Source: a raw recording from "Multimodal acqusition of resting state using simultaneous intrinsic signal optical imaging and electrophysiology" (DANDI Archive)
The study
35 sessions recorded sensorimotor cortex of two anaesthetised squirrel monkeys at rest, with optical imaging and a 32-channel linear electrode array at the same time, so that spontaneous blood-related fluctuations can be compared with local neural activity.

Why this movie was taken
It is one recording of that collection, not chosen for its content: adult male monkey W (6 years), motor/premotor recording site, no stimulus. No dye is used; 630 nm light reflected from the cortical surface is imaged. Left: a still, contrast-stretched reference image of the surface vessels, repeated in every frame. Right: reflectance change (dR/R); mid-gray is none, darker usually means more deoxygenated hemoglobin, brighter less, a slow and indirect sign of neural activity. Single cells are not resolved. Harsh black-and-white speckle is likely glare, the electrode or noise. The 160 frames span 0 to 159 s, each averaging two raw frames (849-1168 of 1810, 2 per second), so 0 s is not the start of the recording. The authors' processed data, apparently filtered to slow fluctuations, are shown with 0.7 px smoothing and fixed contrast of ±0.065%. No motion correction was added. Scale not recorded; the view may be rotated or mirrored. The electrical recording is not shown.

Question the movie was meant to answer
How, if at all, does reflectance vary over time and across the cortical surface and its vessels without a stimulus?

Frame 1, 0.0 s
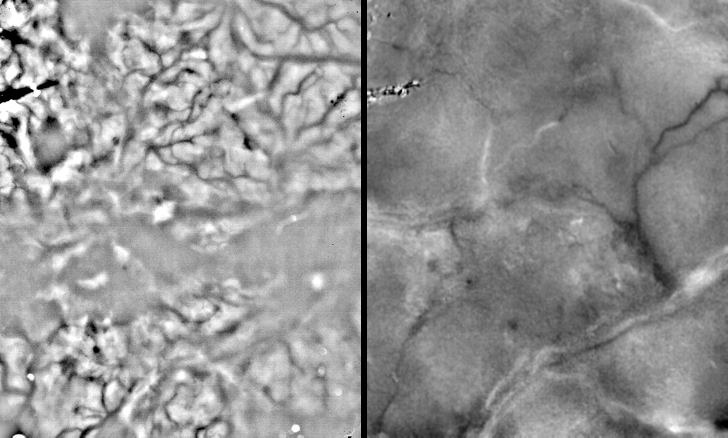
Motor and premotor cortex of an anaesthetised squirrel monkey is at rest here, its neurons and glia fed by surface arteries that dive into a capillary bed and drained by veins that return to the surface. In cortex generally, local activity relaxes arteriolar smooth muscle, partly through astrocytes and interneurons, and the inflow of oxygenated blood usually exceeds what the tissue consumes. Deoxyhemoglobin absorbs 630 nm light far more than oxyhemoglobin, so reflectance follows this balance, along with blood volume. With no stimulus, the experiment asks whether ongoing activity, spontaneous vasomotion or body-wide changes move that balance, and where.

At this moment the vessels depart from baseline more than most of the tissue between them. One branching vessel is darkened along its length, its branches meeting in a broader, darker trunk, as expected of a vein carrying extra deoxygenated blood; a dilated artery could also absorb more, and one frame cannot separate them. Other vessel segments are brighter, and paired bright and dark lines beside a large vessel probably reflect a change in calibre or slight brain movement. The parenchyma is mostly near baseline, with broad, weakly darker and lighter patches, so oxygenation is already uneven without any task.

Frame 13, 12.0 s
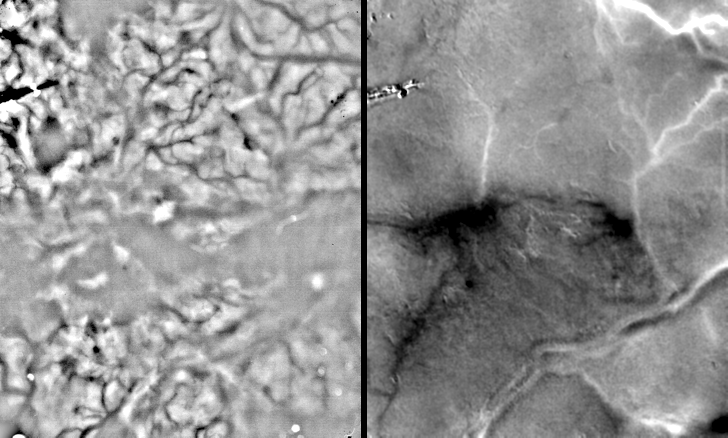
Blood oxygenation or volume swings in opposite directions in neighbouring vascular territories, relative to the field as a whole. The branching vessel darkens until about 4 s, then fades and is brighter than baseline by 10 to 12 s. Meanwhile the vessel crossing mid-field brightens until about 5 s, then reverses and is strongly dark by 12 s. A cluster of converging branches beside the first vessel darkens plainly by about 8 s, and the tissue between the two darkens with it, up to a sharp edge along the vessels, while tissue beyond that edge lightens.

If these are veins, each is probably collecting blood from tissue whose supply rose or fell relative to its oxygen use. Slow arteriolar constriction and dilation with different timing, or local neural activity, could do this. A body-wide swing cannot be judged here. The field average is nearly constant (varying by about 0.0003%, against about 0.014% in small patches), as if a shared signal had been subtracted, so when one territory darkens others must look brighter. In fMRI, removing a global signal is suspected of creating spurious negative correlations (PMC4923135). Reversal within seconds shows the earlier vein-like darkening was transient.

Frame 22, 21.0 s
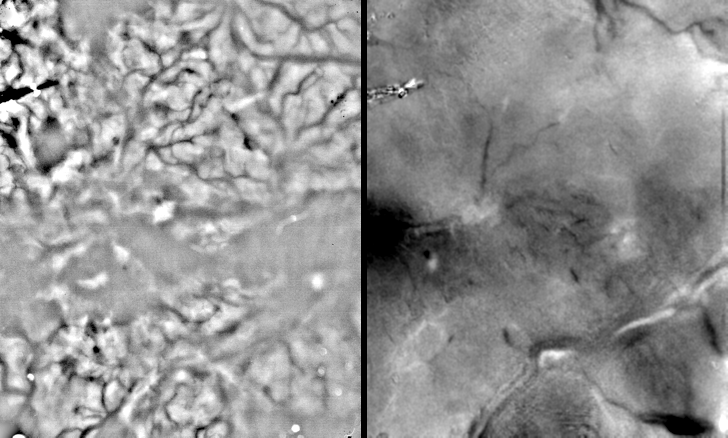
The oxygenation contrast between neighbouring territories deepens, then collapses and partly inverts. This shows a transient swing; a lasting deficit would not survive the filtering to slow fluctuations. Until about 16 s the mid-field vessel and the tissue along one side grow darker, while the branching vessel stays bright and tissue near the upper vessels lightens. Between 18 and 20 s the bright branches fade, an upper vessel turns dark, and the middle of the mid-field vessel clears, brightening at one junction. Its darkness now lingers at one end, perhaps because deoxygenated blood drains that way or because that segment's supply recovers later.

The junction was brightest near 5 s and is bright again by 20 to 21 s, while the outer end is still dark, so no single period describes the vessel. Such spacing is weak evidence for a vascular rhythm: the data hold only fluctuations of roughly 0.01 to 0.1 Hz, and random noise limited to that band also peaks about every 14 s. In anaesthetised rats, arterial vasomotion runs close to 0.1 Hz (PMC12715225), at the edge of what this filtering keeps. Tissue beyond the large lower vessel darkens from about 16 s, so the low-oxygen phase probably shifts between territories. That vessel's edges become unequally bright and dark, more consistent with calibre change or slight movement than oxygenation alone.

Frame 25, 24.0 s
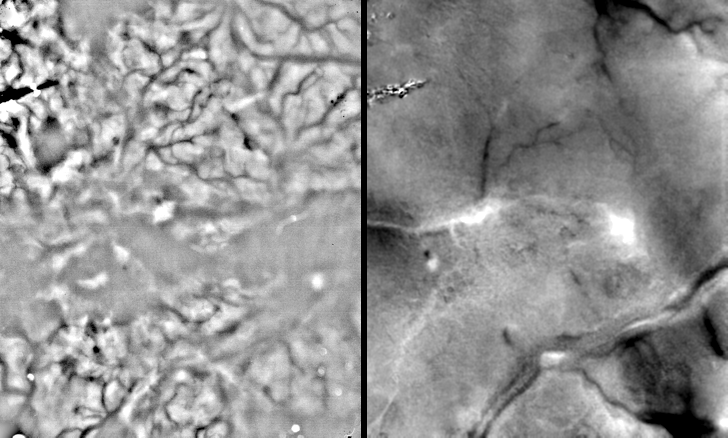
The mid-field territory now completes its swing into a relatively oxygenated phase, while neighbouring vessels swing the other way. Its vessel brightens first at the junction and at a patch near the territory's far edge, and by 23 s brightness also runs along the segment that had stayed dark. There the vessel is already bright at 23 to 24 s while the flanking tissue is still recovering from dark. That favours oxygen-richer blood arriving from elsewhere in the territory, as in a draining vein, over recovery of the adjacent tissue alone; a local volume fall remains possible. Tissue on the vessel's lower side lightens as well.

Over the same 3 s, the upper vessel, the thin branches above the junction and much of the large lower vessel darken steadily, and a sharp edge still separates lighter mid-field tissue from darker tissue beyond it. Probably arterioles supplying these territories dilate and constrict out of step, though calibre change may add to the darkening of the large vessel.

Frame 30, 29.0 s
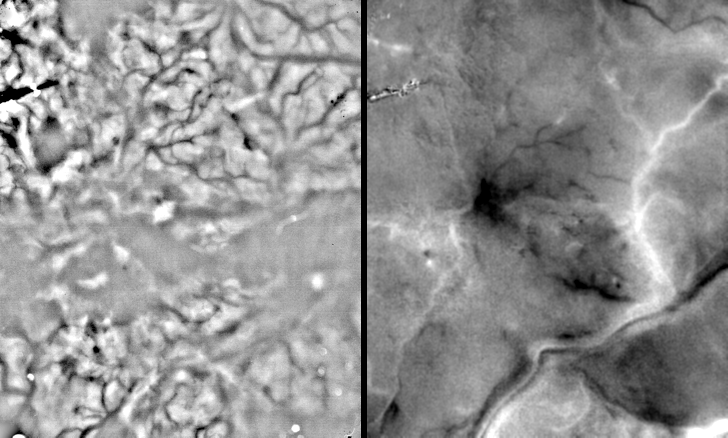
The mid-field territory's oxygen-richer phase breaks up as its two drainage routes go opposite ways. At the junction the vessel is bright until about 26 s, then turns dark within two seconds. The darkness starts at the lower end of the dark feeding vessel and spreads as a halo into surrounding tissue by 29 s, so probably local tissue oxygenation falls as well as that of the converging blood, although a deeper vessel could blur into a similar halo. Small branches near the territory's far edge darken too.

Meanwhile the bright patch at that edge resolves into a branching vessel, brightening first toward the large lower vessel, then along its upper branches from 26 to 27 s, while the upper vessel's darkness fades. Brightness continues past the confluence as a stripe beside dark bands. In a vein this could be oxygen-richer and oxygen-poorer streams running side by side, but slight brain movement or calibre change also makes paired lines along this vessel's edges, so the streams remain a guess. Arterial constriction could also brighten the branch.

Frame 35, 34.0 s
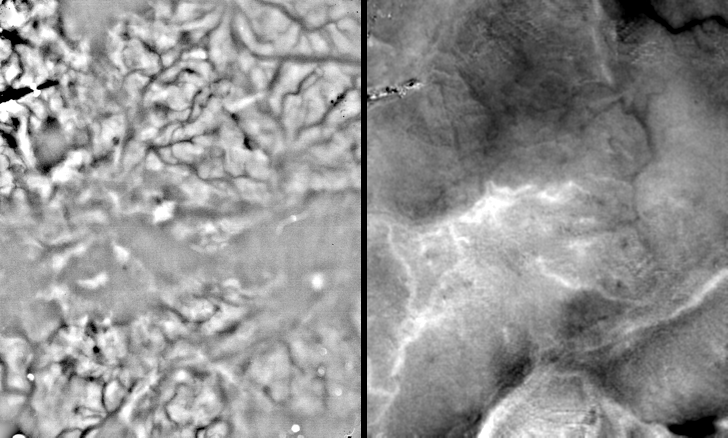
The two neighbouring territories swap phase again, abruptly. Little changes until 31 s; then the dark halo at the mid-field junction clears by 33 s, and the vessel and its surrounding tissue are bright by 34 s. The junction also began brightening near 20 s, so supply or use is fluctuating repeatedly here rather than once, renewing its oxygen or reducing its blood volume. Two recoveries about 13 s apart do not establish a rhythm, since the filtering alone tends to space swings this way.

The branching vessel fades from 32 s and its upper limb turns dark by 34 s. The bright stripe past its confluence fades with it, while the large vessel's other inlet switches from dark to bright. That is what separate venous streams from territories out of step would look like, although slight movement also alters this vessel's edges.

Cortex beyond the mid-field edge darkens broadly, so the edge probably marks a supply or drainage boundary, with arterioles on either side in different phases. Fine ripples near the strongly darkened upper vessel suggest slight movement may add to the contrast there.

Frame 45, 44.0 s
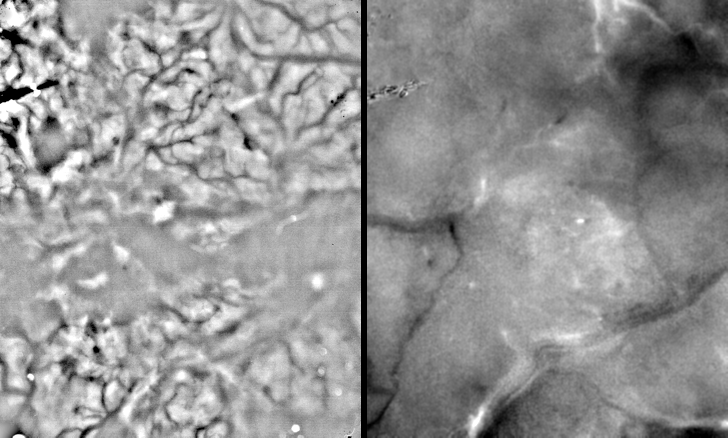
The mid-field territory completes another swing. Its vessel peaks at about 37 to 39 s, now bright along its whole length together with the small converging branches near the far edge, then fades, and one end turns dark by 44 s. Peaks along this vessel fell near 5, 27 and 38 s, so its spacing has halved from about 22 s to 11 s. That is irregular fluctuation, probably from changing arteriolar tone, and not a steady oscillation.

The branch on the trunk's lower side darkens first, near where it joins at 41 s while the trunk is still bright, and the trunk segment beside it follows by 42 to 44 s. The branch entering from above stays bright, so deoxygenated blood probably enters from the lower branch's tissue.

The far-edge branching vessel is in opposite phase, darkest at 37 to 38 s and then fading. Bright and dark stripes run side by side in the large lower vessel from 39 s, which could be unmixed streams or slight movement. The uppermost branches brighten by 42 to 44 s although nearby tissue stays dark, so oxygenated inflow or constriction may precede tissue recovery there.

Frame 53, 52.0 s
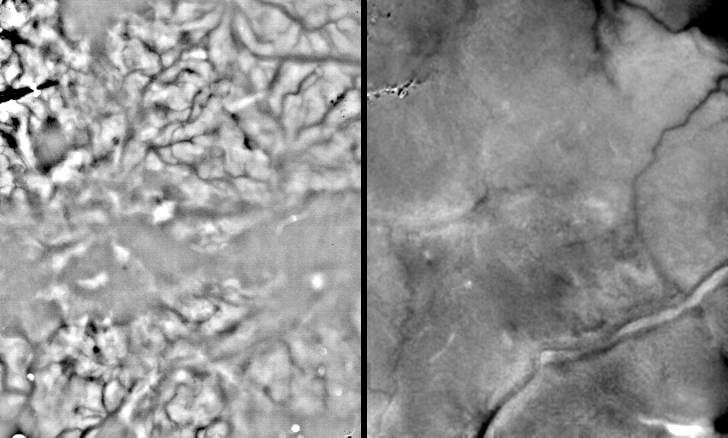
The tissue and vein at the far edge of the mid-field territory now appear in sequence. The cortex beyond that edge is broadly dark at 44 to 45 s. As this haze thins by 47 to 48 s, the branching vessel stands out as a sharp dark line down to the large lower vessel. Along its outer limb the vessel is darkest 2 to 3 s after the flanking tissue, so oxygen-poor blood has probably left the capillaries and is collecting in this vein, though dilation could also darken it. By 51 to 52 s the tissue around its upper limb is lighter than baseline while the vessel is still dark, fitting delayed drainage.

Just inside the edge, a tissue patch brightens strongly to 46 to 49 s, then fades as mid-field tissue darkens.

Between 49 and 51 s, distant vessels switch together: the mid-field trunk turns bright, the uppermost branches dark, and the lower end of the large vessel dark. Because any swing common to the whole field appears to have been subtracted, this cannot be read as a blood-pressure effect; unequal responses to a hidden shared swing, separate local changes, or slight movement at the large vessel's edges remain possible.

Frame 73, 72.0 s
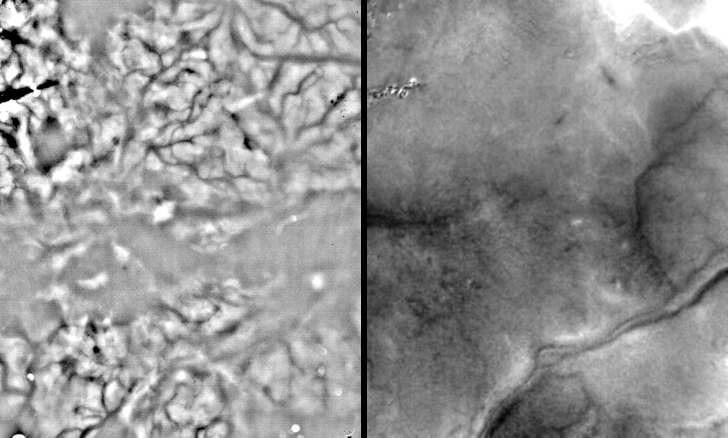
The territory beyond the mid-field edge goes through an oxygen-richer phase and back, with only a weak sign of delayed drainage on the way down. The tissue around the branching vessel's upper limb had already lightened by 52 s. The vessel's dark line is lost by 55 s, and it is bright along its length at 59 to 65 s. At 66 to 67 s the vessel is still neutral to bright while tissue beside it is already slightly dark. It then overtakes the tissue, and both are darkest together at 72 to 73 s, with a broad dark halo around the vessel.

In mid-field, tissue beside the junction and the middle of the trunk are dark at 57 to 60 s. That darkness shrinks to a knot at the junction by 63 s while the outer trunk and its flanks brighten to a peak near 65 s; then trunk and tissue darken together to 72 s. Two separate low-oxygen or blood-rich phases therefore follow each other here, with a partial recovery between, rather than one slow advance.

The dark phases of the branching vessel's lower segment lie about 11 s and then 24 s apart, and the uppermost vessels stay bright from about 59 to 72 s, so territories do not share one fixed rhythm. Variable arteriolar tone or neural activity could explain this, though filtering also shapes the timing.

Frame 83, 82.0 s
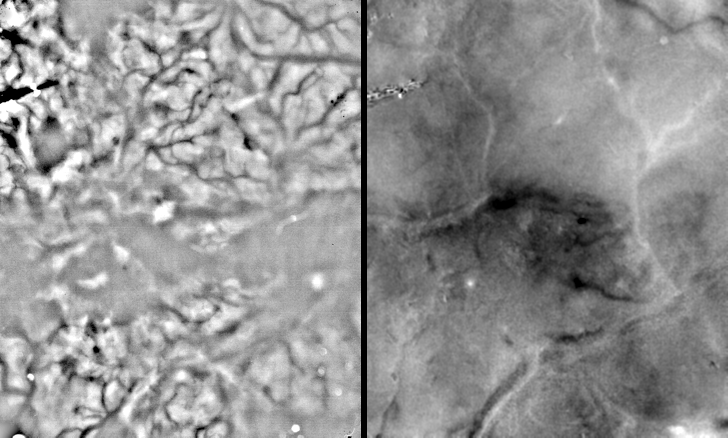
Inside the far edge, the mid-field tissue goes through another deep oxygen-poor or blood-rich phase, about as dark in its upper converging branches as at 12 to 18 s but more local, with the outer trunk less affected. Small converging branches and the territory's upper border darken by 74 s. The darkness fills the patch between them by 76 to 79 s, then fades quickly by 82 s. Probably arteriolar supply there fell relative to use, although a rise in blood volume would look similar. One branch running toward the large lower vessel goes on darkening as the patch above it recovers, so the low-oxygen or blood-rich phase is probably shifting to its own tissue, with delayed drainage as an alternative.

Beyond the edge, the branching vessel switches the other way: its halo thins by 77 s, its upper limb brightens, and it is bright down to the large vessel by 82 s. It brightens although dark branches converge right beside it, so those branches probably contribute little blood to it, or drain elsewhere.

The side branch above the mid-field junction brightens from 77 s, and the trunk is brighter by 82 s alongside a dark band. This fits a side-branch stream of its own, now oxygen-richer.

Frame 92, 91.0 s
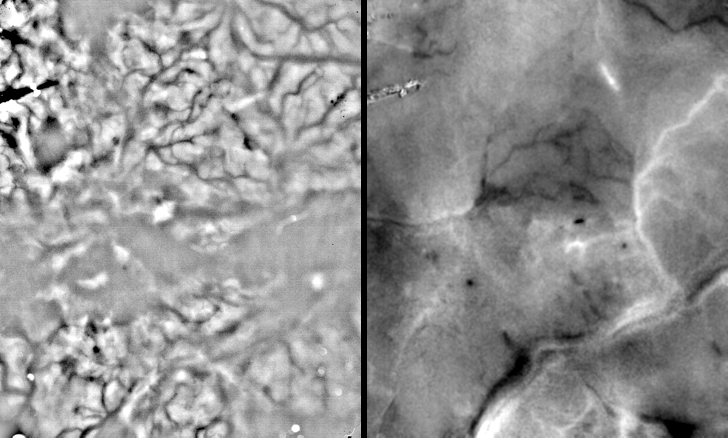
The low-oxygen or blood-rich phase moves out of the mid-field patch into its margins, so recovery in one place coincides with a new fall beside it. Tissue on the lower side lightens from 84 s and the upper converging branches clear by about the same time. The upper border and the junction, however, darken further to a minimum near 86 s, and the lower converging branch does so until about 87 s. These then fade by 91 s as the upper converging branch turns bright. Neighbouring small arterioles probably change tone in turn, although draining of oxygen-poor blood into the marginal vessels could contribute.

Above the border, a fine arcade of branches emerges dark from 86 to 91 s, and the side branch at the junction turns from bright to dark. The low-oxygen phase has probably shifted into this adjoining tissue too, although dilation of small vessels could also darken them.

The branching vessel's limbs separate: one brightens strongly from 84 s, the other fades except for a short segment. Oxygen-richer blood probably enters mainly through the first. Past the confluence a bright stripe strengthens by 88 to 91 s while the other inlet darkens, which could be unmixed streams.

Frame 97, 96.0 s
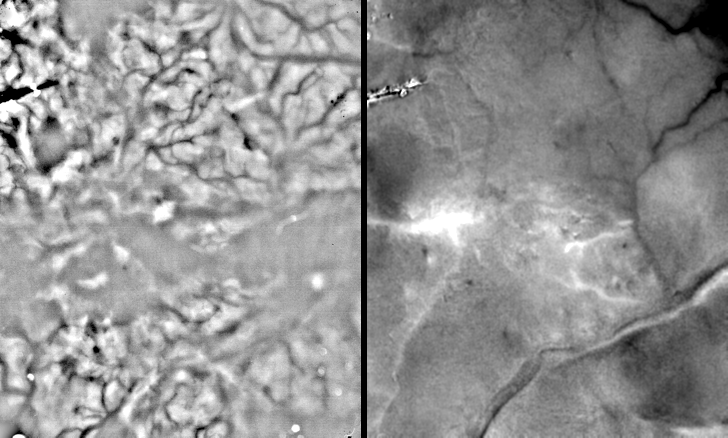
The two territories trade phase again within about 4 s. At the mid-field junction the trunk brightens from 92 s within a widening halo, so the tissue is probably regaining oxygen or losing blood volume along with the vessel. Recovery spreads into the adjoining arcade tissue: its lower border clears first, then the darker patch and fine branches fade by 96 s.

The branching vessel loses its brightness by 93 s. Its outer limb turns dark from 94 s and the line reaches the large lower vessel by 96 s, while tissue inside its bend stays light, favouring oxygen-poorer blood arriving from upstream, although dilation could also darken it. Even at 92 to 93 s a thin dark line edges the lower segment on the arcade side, below where dark arcade branches meet it. That suggests the arcade does feed this vein, as an unmixed side stream.

Past the confluence the broad bright stripe fades while the other inlet brightens, consistent with inputs exchanging phase.

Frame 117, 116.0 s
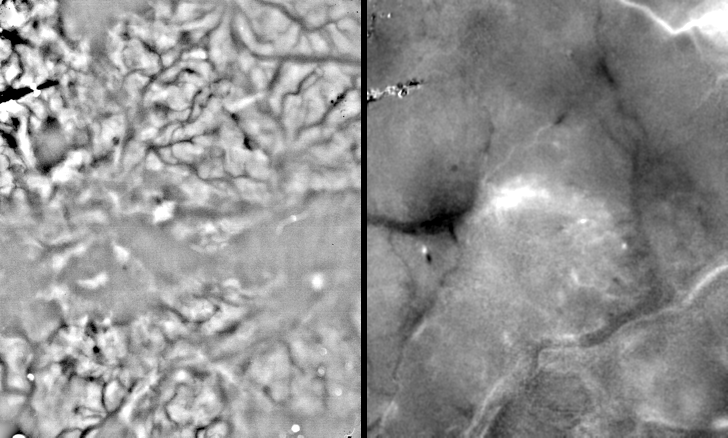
The mid-field territory splits into two neighbouring units moving in opposite directions, so oxygen supply or blood volume is regulated on a finer scale than the territory as a whole. The trunk's brightness narrows by 99 s, while two thin branches on its lower side are bright at 103 to 106 s. All of these then reverse, and a dark halo surrounds the trunk by 113 s and deepens by 116 s. Directly beside it, tissue along the upper border brightens from 106 s and stays bright. Arterioles feeding the two patches probably change tone independently. The sharp boundary suggests the bright tissue contributes little blood to this trunk, although dilation could also darken the trunk.

In the branching vessel, darkness shifts from the outer limb to the inner limb by 109 to 113 s. Its sharp line then dissolves into hazy dark tissue at 116 s. Here the vessel darkens before much of that tissue, favouring oxygen-poor blood from upstream. A dark stripe continues past the confluence while the other inlet brightens, again fitting unmixed streams.

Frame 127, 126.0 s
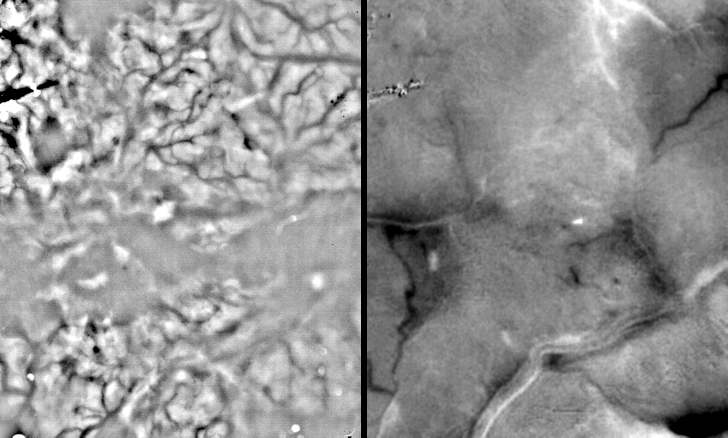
The cortex beyond the far edge gives a clear tissue-then-vein sequence. The upper tissue there darkens from 118 s and is darkest at 121 to 124 s, while tissue just below it lightens. A vessel crossing the dark patch stands out from 123 s and stays sharply dark at 126 s, after the tissue has largely recovered. Oxygen-poor blood has probably left the capillaries and is still draining, though dilation could also darken this vessel.

The mid-field border tissue does the reverse. Its brightness spreads toward the far edge and peaks near 121 s, then is nearly gone by 126 s, when small branches near that edge turn dark. The abrupt loss between 124 and 126 s suggests a rapid change in supply or blood volume, perhaps sharpened by filtering.

At the junction, the trunk's halo clears and a thin bright line appears along it by 123 s, while the wedge of tissue and branches on its lower side darkens. The low-oxygen phase probably shifts there, again showing separately regulated patches.

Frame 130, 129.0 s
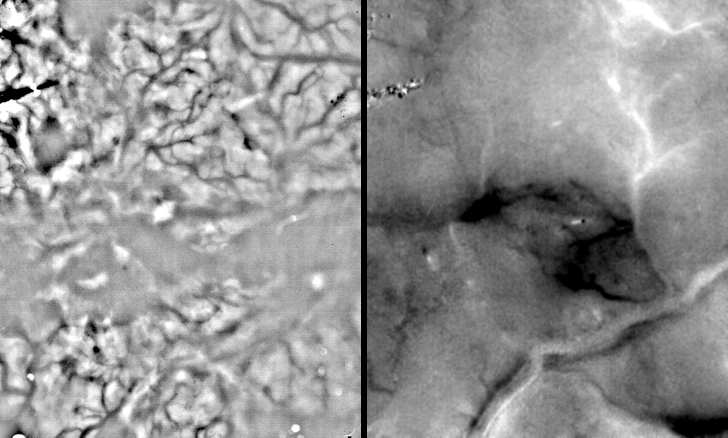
The mid-field tissue inside the far edge enters a low-oxygen or blood-rich phase within about 2 s, while the territory beyond the edge becomes oxygen-richer. At 127 s the converging branches and the junction are darkening. By 128 to 129 s the upper border and patch between them are strongly dark, much as near 79 s but across a wider area. Arteriolar supply there probably falls relative to use; such speed also allows dilation of small vessels.

Beyond the edge, the vessel crossing the recovered upper tissue fades last, nearly gone by 129 s, completing the delayed drainage seen earlier. The branching vessel brightens along its limbs and down to the corner where the dark branches meet; below it, only a thin dark line follows the edge. Oxygen-poor inflow probably joins there, which weakens the 82 s view that these branches contribute little.

The wedge on the trunk's lower side recovers meanwhile, so adjacent mid-field patches again exchange phase.

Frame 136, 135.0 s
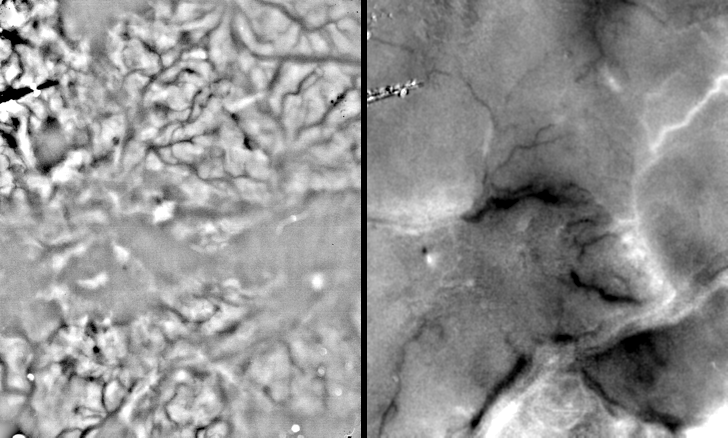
The mid-field tissue begins to regain oxygen or shed blood volume from its two ends, and its veins clear later. Darkness holds until 131 s. The tissue inside the far edge then lightens and is bright by 134 to 135 s, leaving the converging branches as sharp dark lines. At the other end, tissue beside the outer trunk lightens from about 130 to 132 s while the trunk stays a thin dark line, turning bright only at 134 to 135 s, 1 to 2 s after the tissue. This order fits arteriolar supply recovering first and oxygen-poor blood then washing out, although volume could contribute. The upper border remains dark, so recovery is again patchy.

Above that border, fine arcade branches darken from 132 s with little change in nearby tissue, suggesting oxygen-poor drainage or dilation confined to those vessels.

The branching vessel's limbs separate: the inner one fades as the uppermost vessels and tissue darken, while the outer stays bright. Its lower segment brightens as the adjacent tissue recovers, supporting local inflow there. Tissue across the large lower vessel falls below baseline from about 129 to 130 s and darkens further, again out of phase.

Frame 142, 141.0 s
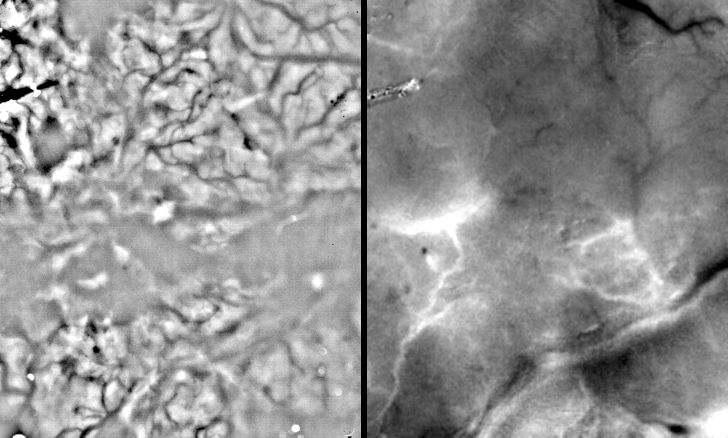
The mid-field territory's oxygen-richer phase now reaches its vessels, supporting supply recovering before drainage. Tissue inside the far edge is already bright at 135 to 136 s; the converging branches lose their darkness by 137 s, then stand out bright from 139 s as the tissue between them fades. The upper border also recovers, but only to near baseline.

At the junction, the trunk's halo strengthens and a lower branch brightens from 137 s. Its brightness extends away from the junction over 3 to 4 s, replacing a dark line, while tissue beside its far end darkens. Oxygen-richer blood has probably arrived from elsewhere, though arterial constriction could look similar.

Beyond the edge, the phase reverses. The outer limb fades by 139 s and the branching vessel's lower part becomes faintly dark. Above it, the dark haze contracts as an uppermost vessel turns sharply dark, again fitting delayed drainage. The arcade does the opposite: its branches fade as surrounding tissue darkens, so their earlier darkness did not come simply from draining that tissue; dilation or upstream blood is more likely.

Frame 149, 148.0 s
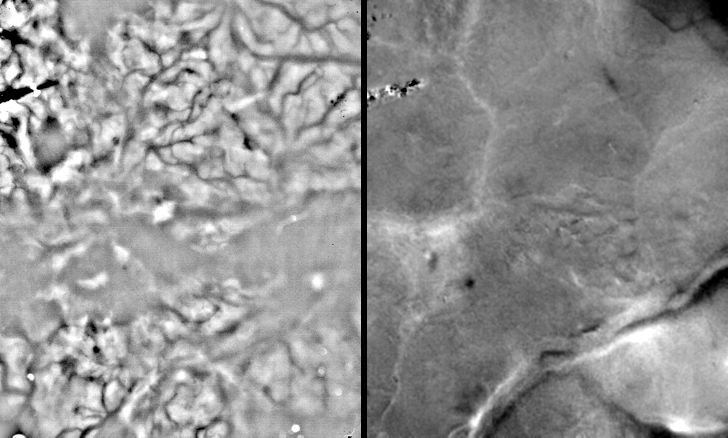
The territories exchange phase again, fastest between 143 and 146 s, and the mid-field oxygen-richer phase ends. The trunk and its lower branch fade from 144 s. The converging branches outlast much of the surrounding tissue's brightness, then break up by 147 to 148 s, consistent with oxygen-richer blood clearing from veins last.

Above the border, the broad dark arcade tissue lightens to near baseline by 146 s. The side branch shows a thin bright line by 144 s and is bright along its length at 146 s, even as the trunk it joins dims. This fits tissue recovery followed by drainage through a separate input, although arterial constriction could also brighten it.

Across the large lower vessel, tissue turns from dark to strongly bright, probably through rising supply relative to use or falling blood volume. Sharp paired lines along that vessel appear together with fine relief-like ripples in mid-field. Ripples in separate parts of the field share one time course, which points to slight movement of the whole brain and makes paired lines alone weak evidence for unmixed venous streams.

